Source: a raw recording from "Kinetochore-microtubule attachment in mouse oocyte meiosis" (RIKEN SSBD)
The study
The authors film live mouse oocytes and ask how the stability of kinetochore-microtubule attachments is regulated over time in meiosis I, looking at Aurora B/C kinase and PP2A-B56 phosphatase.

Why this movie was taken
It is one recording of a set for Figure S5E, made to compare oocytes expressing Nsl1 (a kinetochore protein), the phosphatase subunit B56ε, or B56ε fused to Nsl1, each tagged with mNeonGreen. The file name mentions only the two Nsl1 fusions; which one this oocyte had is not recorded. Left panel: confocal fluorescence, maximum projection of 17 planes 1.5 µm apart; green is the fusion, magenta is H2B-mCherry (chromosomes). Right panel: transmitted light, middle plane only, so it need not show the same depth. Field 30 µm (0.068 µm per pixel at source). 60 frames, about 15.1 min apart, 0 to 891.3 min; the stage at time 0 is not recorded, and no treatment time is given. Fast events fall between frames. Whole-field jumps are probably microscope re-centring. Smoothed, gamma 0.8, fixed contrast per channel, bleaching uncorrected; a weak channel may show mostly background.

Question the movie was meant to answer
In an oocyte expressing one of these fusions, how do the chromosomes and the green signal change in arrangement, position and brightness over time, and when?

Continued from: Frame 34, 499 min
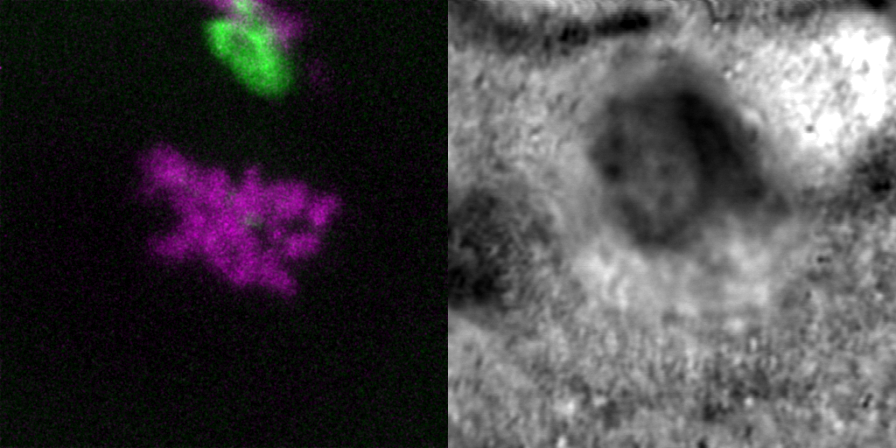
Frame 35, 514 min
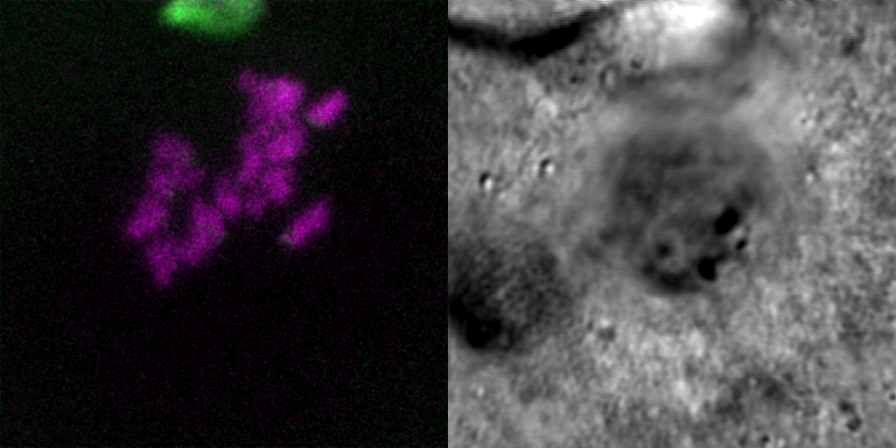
The chromosomes are individualising in what is probably early prometaphase II, and the visible set now looks more likely to belong to the oocyte. The H2B-mCherry group has spread from about 13 by 10 µm to roughly 15 by 15 µm and split into irregular clusters with gaps. Two compact rods, about 3 µm long and nearly parallel, now stand free at one edge; they are probably dyads, the paired sister chromatids left after homologues separate. New microtubules are probably pushing chromosomes apart, although a changed viewing angle may add to the apparent spread. No metaphase II plate has formed.

Granular cytoplasm surrounds this region in transmitted light, which supports the oocyte as its owner. The dark rounded body overlapping the chromosomes is probably a vacuole or droplet rather than the spindle: chromosomes extend past its edge, and a second such body lies nearby. Dark granules at its edge do not match the chromosomes.

The mNeonGreen structure remains concentrated near the apparent cortex, but is cut off. A focus at one rod's end, with a few others among the clusters, fits kinetochores lying at dyad ends, though most remain faint.

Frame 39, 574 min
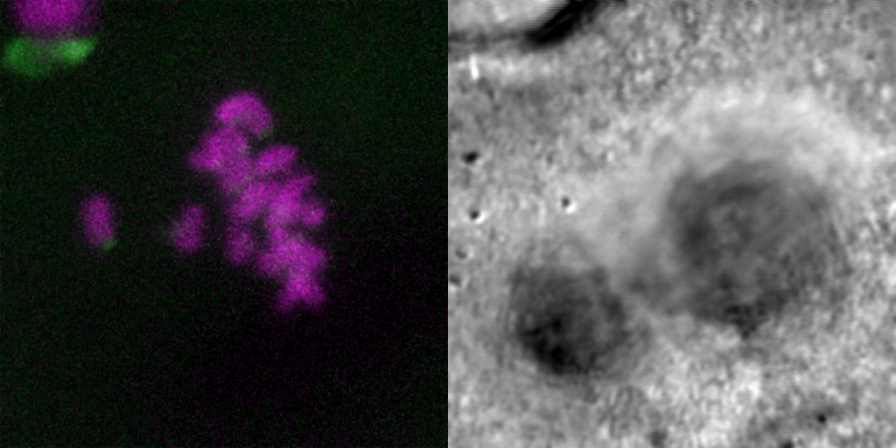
The oocyte has moved through prometaphase II, first scattering its dyads and then starting to congress them. Between 514 and 529 min the H2B-mCherry chromosomes spread from about 15 to 20 µm or more, leaving many as separate rods. The outliers on one side are no longer separate by 559 min, nor those on the opposite side by 574 min, when most chromosomes form an oblique band about 16 by 7–9 µm. A bipolar meiosis II spindle is probably gathering them, though a change in view could narrow the group. Two bodies remain off the band, so alignment is incomplete.

The mNeonGreen fusion marks one end of several rods, persistently on the farthest outlier from 544 min. This fits kinetochores on dyads, whose paired sister centromeres lie at one end.

The second chromosome set reappears, compact, just beyond the bright mNeonGreen structure, strengthening its midbody reading and the polar-body assignment of that set. The dark rounded body keeps its form while chromosomes move well outside it, and the cytoplasmic mNeonGreen signal is slightly weaker over it, as expected of a vacuole or droplet.

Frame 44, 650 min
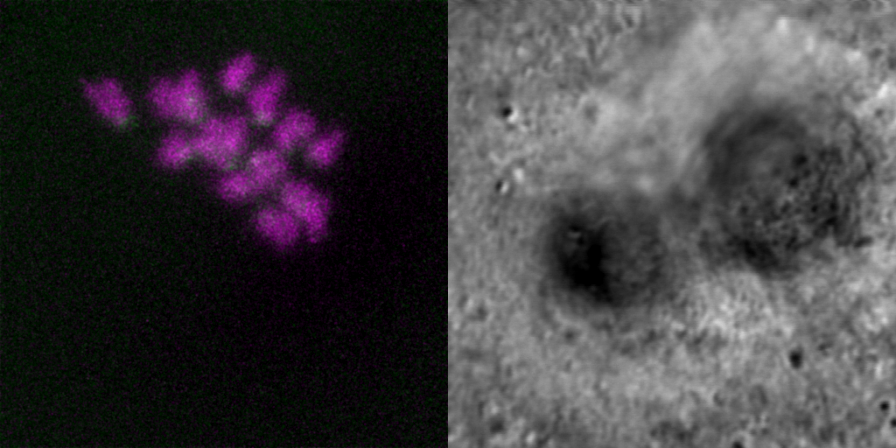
The oocyte is still in prometaphase II: it has recovered one stray dyad and drawn another closer, but has not formed a metaphase plate. The nearer outlier merges with the band by 589 min. The farther one, about 9 µm to the band's side at 574 min, lies just off one end of the group from 604 min and within about 3 µm at 650 min. It keeps its weak mNeonGreen end toward the group, as expected if kinetochore-bound microtubules or motors were drawing it in, although rotation of the whole group could contribute.

The band itself loosens at 604 min, compacts somewhat by 634 min, then shows gaps again. It is still about 15 by 9–10 µm without the outlier, so the congression I inferred at 574 min has not progressed steadily. Changing attachments or spindle tilt could explain this.

Faint mNeonGreen also marks some inward-facing dyad ends, consistent with centromeres inside and arms outside. The midbody candidate and polar-body chromosomes have left the field, so their fate is unknown.

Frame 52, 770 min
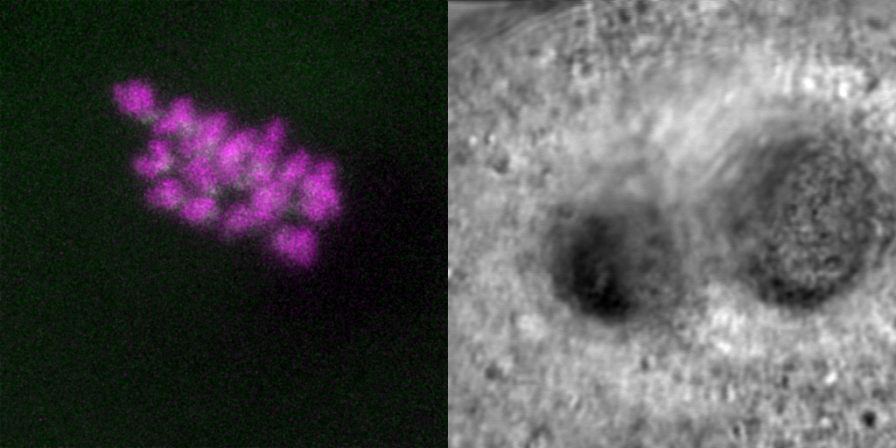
The oocyte remains in prometaphase II or an imperfect metaphase II, and its dyad group keeps widening and narrowing without a lasting gain in alignment. At 665–725 min the group was mostly about 11–12 µm across, and several dyads stood off its side. They were drawn in stepwise, and by 770 min the belt measures about 17 by 8–9 µm, similar to its width at 634 min. The long-standing outlier closed its gap by 710 min but still marks one tip, and no tight plate exists.

Several dyads keep mNeonGreen ends inward and arms outward, notably at 725 min, and a small gap opens inside the belt at 770 min. This would fit a metaphase II plate viewed obliquely, with centromeres inside; part of the narrowing could therefore be spindle tilt.

The fusion is also increasing on the chromosomes: beyond the foci, a diffuse signal over the chromosome bodies has about doubled above its surroundings since 650 min, clearly more than H2B-mCherry rose. Part of the higher cytoplasmic signal at 770 min may be optical, because the transmitted image is brighter too, but continued expression with more chromosome-bound fusion is likely.

No anaphase II separation has occurred, although the expected metaphase II arrest cannot yet be inferred.

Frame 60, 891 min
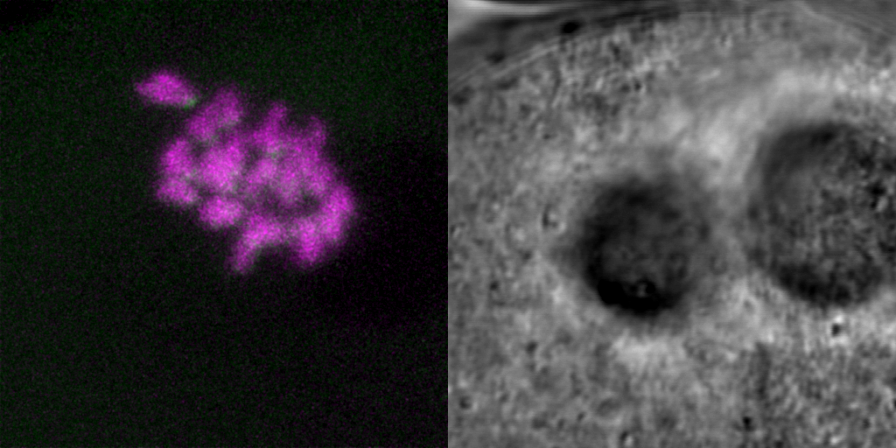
The oocyte ends the recording with its dyads still condensed and together about 6.5 hours after they began spreading for meiosis II, with no visible anaphase II. In other vertebrate oocytes, Emi2 restrains the anaphase-promoting complex at metaphase II (PMC11811201). That arrest would fit, but so would delayed prometaphase II, since no tight plate was captured.

The H2B-mCherry belt loosens by 786–801 min, narrows to about 8–9 µm by 816–861 min, then widens to a gapped rosette 10–11 µm across at 891 min, many arms outward. A tilting plate could do this without any real gain or loss of alignment.

The outlying dyad nearly touches the group at 816 min but separates again. Its mNeonGreen end keeps facing inward and the body tapers toward it at 891 min, as expected if microtubules hold its centromere without completing congression.

The fusion is stronger on the chromosomes than at any earlier stage of meiosis II, both as inward foci and as a diffuse signal over the chromosome bodies, and it levels off after about 830–860 min. Its foci sit where kinetochores should, but they cannot identify the fusion or show attachment stability.

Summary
A mouse oocyte divides its chromosomes using a spindle built without centrosomes. Microtubules gather and orient the bivalents until cohesion is cut. Here the germinal vesicle was intact at 0–15 min and breaking down by 30–45 min. Bivalents individualised from 60 min and spread across about 20 µm by 91–121 min. They reshuffled without a lasting axis until about 227 min. From 242 min, and more convincingly by 287–302 min, they were stretched nearly parallel with mNeonGreen foci at their ends, as expected of biorientation. Congression stayed incomplete: bodies strayed toward a pole and were probably recovered up to 378 min.

Anaphase I probably began between 408 and 423 min, a little over six hours after nuclear envelope breakdown, and a polar body probably formed. The chromosomes stayed condensed, clustered by 453 min, then spread from 483–499 min without re-forming a nucleus. Rod-like dyads scattered, then regrouped by 574 min. They remained a loose belt or rosette that widened and narrowed until 891 min, with no visible anaphase II. Either metaphase II arrest or delayed prometaphase II would fit.

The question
Largely answered for arrangement and timing. Chromosomes go from diffuse chromatin (0 min) to scattered bivalents (91–227), a shared stretch axis (242–408), two separated groups (423), then spreading and loose regrouping of dyads (499–891).

The mNeonGreen fusion is weak but follows a clear course. Its faint signal is excluded from the germinal vesicle at 0–15 min and briefly fills the nuclear region at 30 min. Kinetochore-like foci appear from about 60–91 min, brighten until about 257 min and stay bright to 393 min. Between 408 and 438 min they fade below detection on the chromosomes while the fusion collects as a band between the separating groups and then as a compact, much brighter body. A few foci return at 483 min. During meiosis II inward-facing foci and a diffuse signal over the chromosomes strengthen until about 830–860 min. These are relative display brightnesses, not protein amounts. The fusion's identity, attachment stability and any effect on timing remain unknown without a matched control.

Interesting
1. The fusion leaves detectable kinetochore foci as it fills the space between separating chromosomes at 423 min and forms a persistent hollow structure from 438 min. Two other oocytes of this set show the band and compact body and one does not, so central-spindle and midbody recruitment is probable and may depend on the construct. Mouse oocyte midbodies hold ribonucleoproteins and translate (PMC10654508), so local synthesis of the fusion is one possible cause. Label tubulin and a midbody protein, compare each fusion with mNeonGreen alone, and block translation at telophase.

2. Displaced bivalents seem to correct their orientation. One near a pole at 302–317 min has both foci facing the group and then rejoins it; another at 347 min has its foci on the poleward side, and at 363 min is stretched with a focus at each end. This fits release and remaking of attachments, but microtubules are unlabelled. Anaphase then began without a tight plate having been captured; mouse meiosis I can proceed with misaligned bivalents (PMC3898714), though 15-minute intervals and spindle tilt could hide a plate. Image faster with tubulin and Mad2, then count chromosomes in the egg.

3. One dyad seems to stay outside the meiosis II group from about 544 to 891 min, its mNeonGreen end usually facing inward. It may be tethered by one-sided attachment; I am moderately sure of its persistence but unsure of the cause. Test with cold-stable microtubule staining and centromere labels, which would also detect a single chromatid.

